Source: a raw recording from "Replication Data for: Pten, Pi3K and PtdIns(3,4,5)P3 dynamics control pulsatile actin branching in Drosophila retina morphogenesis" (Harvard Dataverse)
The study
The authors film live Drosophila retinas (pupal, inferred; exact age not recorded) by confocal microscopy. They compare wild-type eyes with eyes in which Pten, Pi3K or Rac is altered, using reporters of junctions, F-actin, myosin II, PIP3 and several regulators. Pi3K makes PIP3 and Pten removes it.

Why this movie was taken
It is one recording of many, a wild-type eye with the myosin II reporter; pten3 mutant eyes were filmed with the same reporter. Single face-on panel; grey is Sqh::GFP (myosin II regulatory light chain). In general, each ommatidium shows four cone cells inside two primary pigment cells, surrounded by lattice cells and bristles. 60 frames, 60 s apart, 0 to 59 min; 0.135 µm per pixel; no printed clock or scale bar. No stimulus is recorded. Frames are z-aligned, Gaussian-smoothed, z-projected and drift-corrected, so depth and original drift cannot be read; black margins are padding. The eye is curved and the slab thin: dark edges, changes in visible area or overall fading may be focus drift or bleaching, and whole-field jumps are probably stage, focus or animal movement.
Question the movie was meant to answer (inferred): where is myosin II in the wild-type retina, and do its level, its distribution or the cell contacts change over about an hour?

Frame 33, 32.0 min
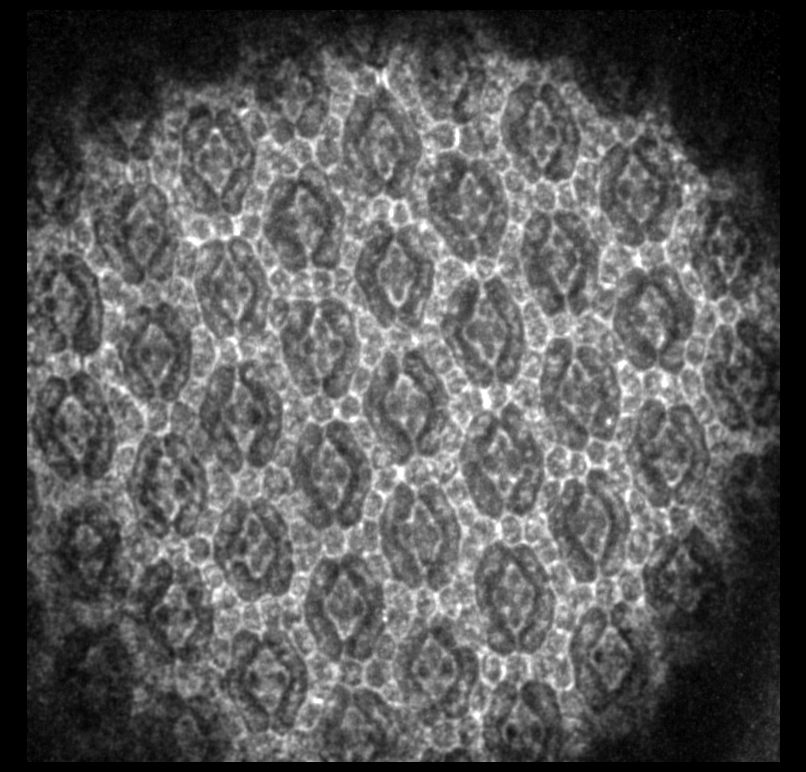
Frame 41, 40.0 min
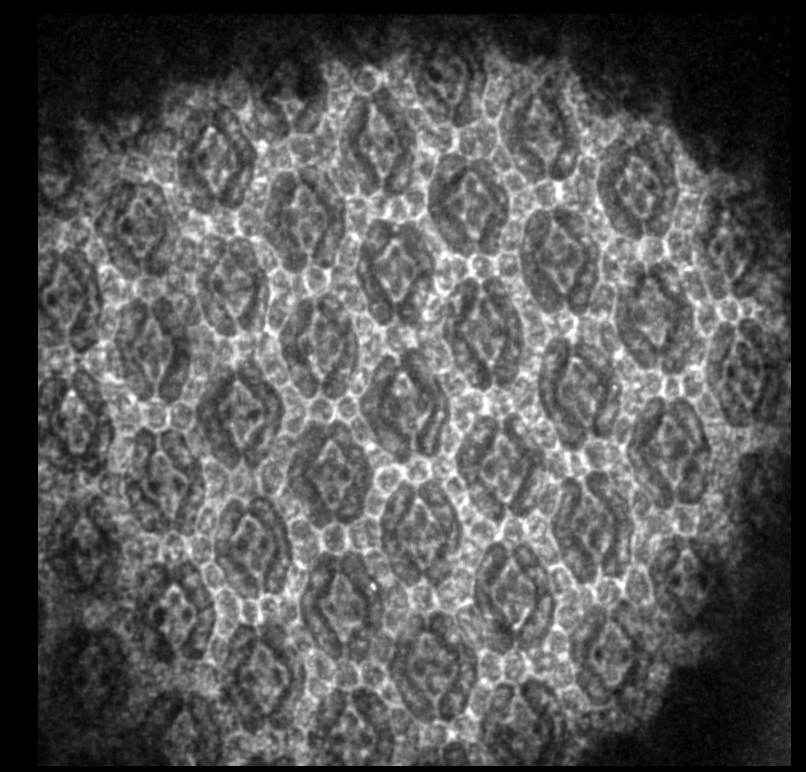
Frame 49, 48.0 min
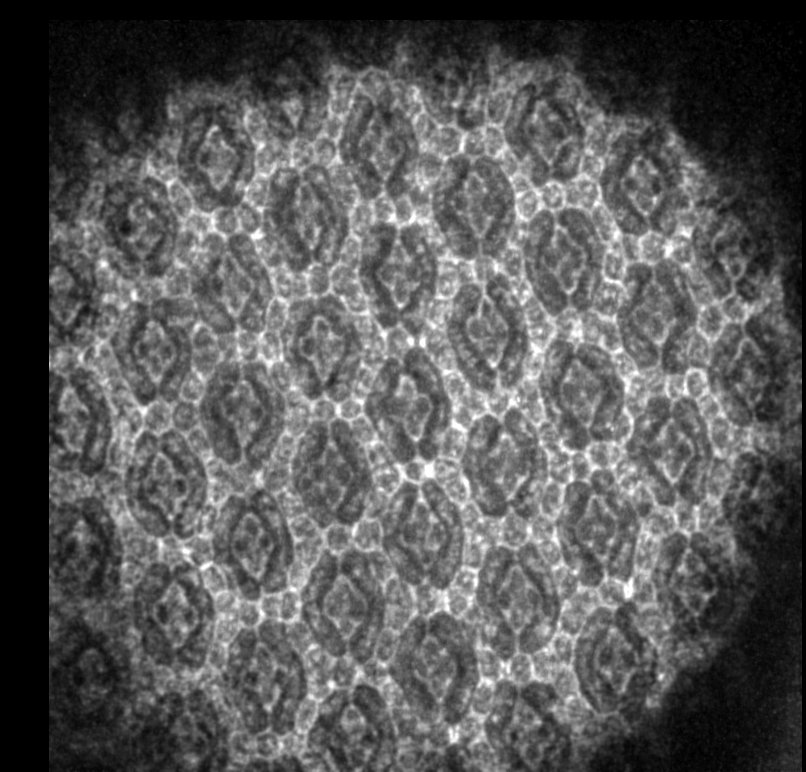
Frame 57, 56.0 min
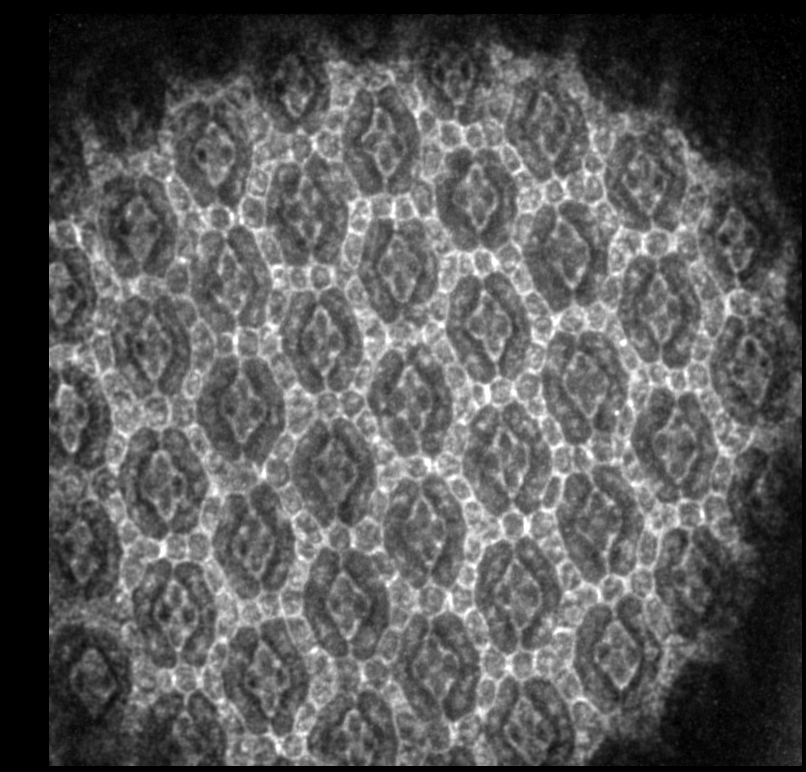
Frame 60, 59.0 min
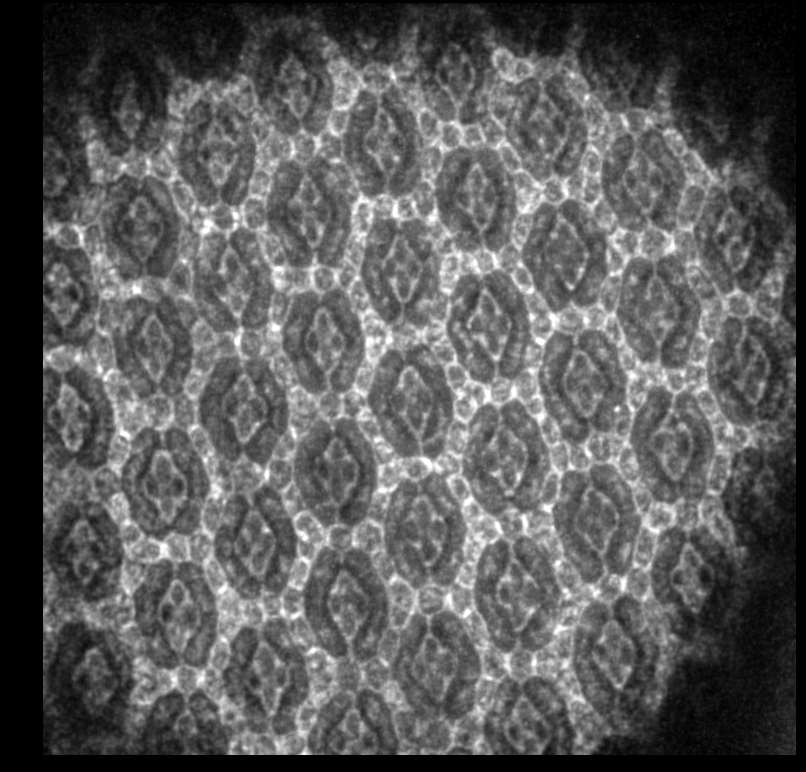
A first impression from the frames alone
A lattice cell looks compact, then becomes a broad cell ringed by myosin, then loses the ring. Seen: around 33 min the group's signal gathers into a bright branched contact with small cell outlines; by 38 min one cell has a bright closed outline; from 42 to 47 min a broad rounded cell has a nearly continuous bright perimeter; at 48 min the ring is broken up, and two or more outlined cells are clear again by 52. Known: perimeter myosin usually tends to constrict an apical surface. Inference: here a ring coincides with a large apical area, so the ring may be a braking response to stretch that precedes re-contraction, or the cell may be pushed out by protrusive actin. The order of area and ring intensity would separate the two. I cannot be sure that the same cell is followed from 33 to 38 min.

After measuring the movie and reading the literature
Myosin ring thins as eye cells widen
In one fly-eye movie the supposedly broad, myosin-ringed cell is probably two neighbouring cells with a faint shared border, and in 59 of 63 tracked cells the ring of the motor protein myosin was denser when the cell was smaller.

Missing tests first. The reader's idea needs the identified cell, a border drawn from an independent marker, and the order of ring and area. The close-up was not supplied, Lifeact outlines looked too diffuse for borders, and one-minute frames cannot settle order. No perturbation exists here, so cause is untested.

The cell. Of three candidate lattice groups, A fits best. Its broad left outline at 42-47 min contains an upper and a lower lobe with a contact between them, clear at 44-47 and 50-53 min, faint around 40-43 and 48-49 min, and with no lobe pair found at 37 and 43 min. Probably this is two cells, which is the reader's own refutation; medial clumps keep it from certainty. Traced as one object, the ring is less closed at its largest area (0.55) than at 33 min (0.69).

The tracked cells. Ring density falls as area rises in 59 of 63 tracks (mean r -0.28, null about -0.02), at the same time or about a minute earlier. On simulated isolated cells the method returns -0.05 with no coupling and +0.60 with in-phase coupling. The sign repeats more weakly: 29 of 37, 66 of 83 (wild type) and 75 of 89 (pten3).

Against this reading. Ring closure is weakly positive with area in both other wild-type movies (+0.07, +0.06), though weakly negative here. Closure is scored against medial myosin, which itself falls with area, so this may not reflect the ring. That same medial fall (-0.10 here, -0.18 and -0.19 there) means the relation is not specific to the ring. B-left goes the other way, but shrinks through the window. Six of 63 cells did show larger area with a more closed ring at the stated times; nine showed the reverse.

Could processing make it? Partly. Gaussian smoothing and z-projection can blend neighbouring rings in small cells and merge signal from other depths; border and ring share a channel; borders, though not ring values, were averaged over time. The simulation rules out simple contour bias as the main source, but did not include crowded neighbours.

Explanation and novelty. Contraction, dilution, or optical crowding could each contribute. A protrusive actin push is not excluded. The nearest opened paper, in fly notum, reports the same sign and approximate lead for single junctions (PMC5703647); oscillating junctional actomyosin in this tissue is stated as known (PMC12848579). The source and three sister papers were unreadable. Little, if anything, is left as new.

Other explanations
1. Braking ring recruited by stretch (first reader): predicts denser or more closed rings at, or just after, large area. Against: density negative in 229 of 272 tracks over four movies; at positive lags it only returns to zero and reaches +0.125 at 8 min, about what the area rhythm's own autocorrelation gives. For: weakly positive closure in two wild-type movies. But closure is scored against the cell's own medial level, which falls as area rises, so it can rise with no change in the ring. About 6%.
2. Protrusive actin pushes the cell out: Lifeact ring against area +0.10 (15 of 37 negative) and +0.03 (36 of 83 negative), near the null. Not established, not excluded; needs no myosin brake. About 15% as a contributor.
3. Passive dilution: right sign, partial slope, and medial myosin falls too. Not separable from contraction; the 1 min lead is too small to decide.
4. Border and ring share a channel: isolated-cell simulation gives -0.05 bias, too small for the main movie. It did not model neighbours, so crowding is untested and could matter more for the weaker effects.
5. Focus drift or bleaching: local normalisation and the cross-cell null argue against a field-wide cause; local depth changes remain possible.

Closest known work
Nearest opened: PMC5703647 (Curran 2017, passages). Fly notum, Sqh-GFP: junctional myosin is negatively correlated with junction length and rises about 30-60 s before shortening. Same: sign and approximate lead. Differs: tissue; single junctions, not whole perimeters.

PMC12848579 (2026, passages opened): states that medial-apical actomyosin pulses in lattice cells and oscillating contraction and growth of junctional actomyosin were already shown in the pupal eye (citing Del Signore 2018, Malin 2022 and 2024, Rosa-Birriel 2024). Same tissue and kind of event; I did not see those data.

PMC11001887 (2024, passages opened): basal myosin pulses that follow local area increase in follicle cells, the nearest precedent for the reader's idea. Differs: basal surface, oogenesis.

PMC5856465, PMC10737437, PMC8908789: tried, not in the open collection.

Left as new: at most whole-perimeter numbers for this tissue, and those may already be in the unread papers.

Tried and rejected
Watershed with label propagation lost cells with faint borders; replaced by a closed radial contour tracker. One wrong seed for A-right was redone. Cone-cell tracks were removed by hand: 63 of 82 kept. The first run on other movies did not complete and was repeated with stricter filters. Search for the described sequence (area up more than 8%, ring more closed at 42-47 than at 32-35 min): 6 of 63 cells, against 9 with less closure; over all windows 264 against 381. So such sequences do occur, in the minority. Not run: border from an independent membrane marker (Lifeact outlines looked too diffuse), a crowded-neighbour simulation, raw z-stacks (not available), perturbation of myosin.

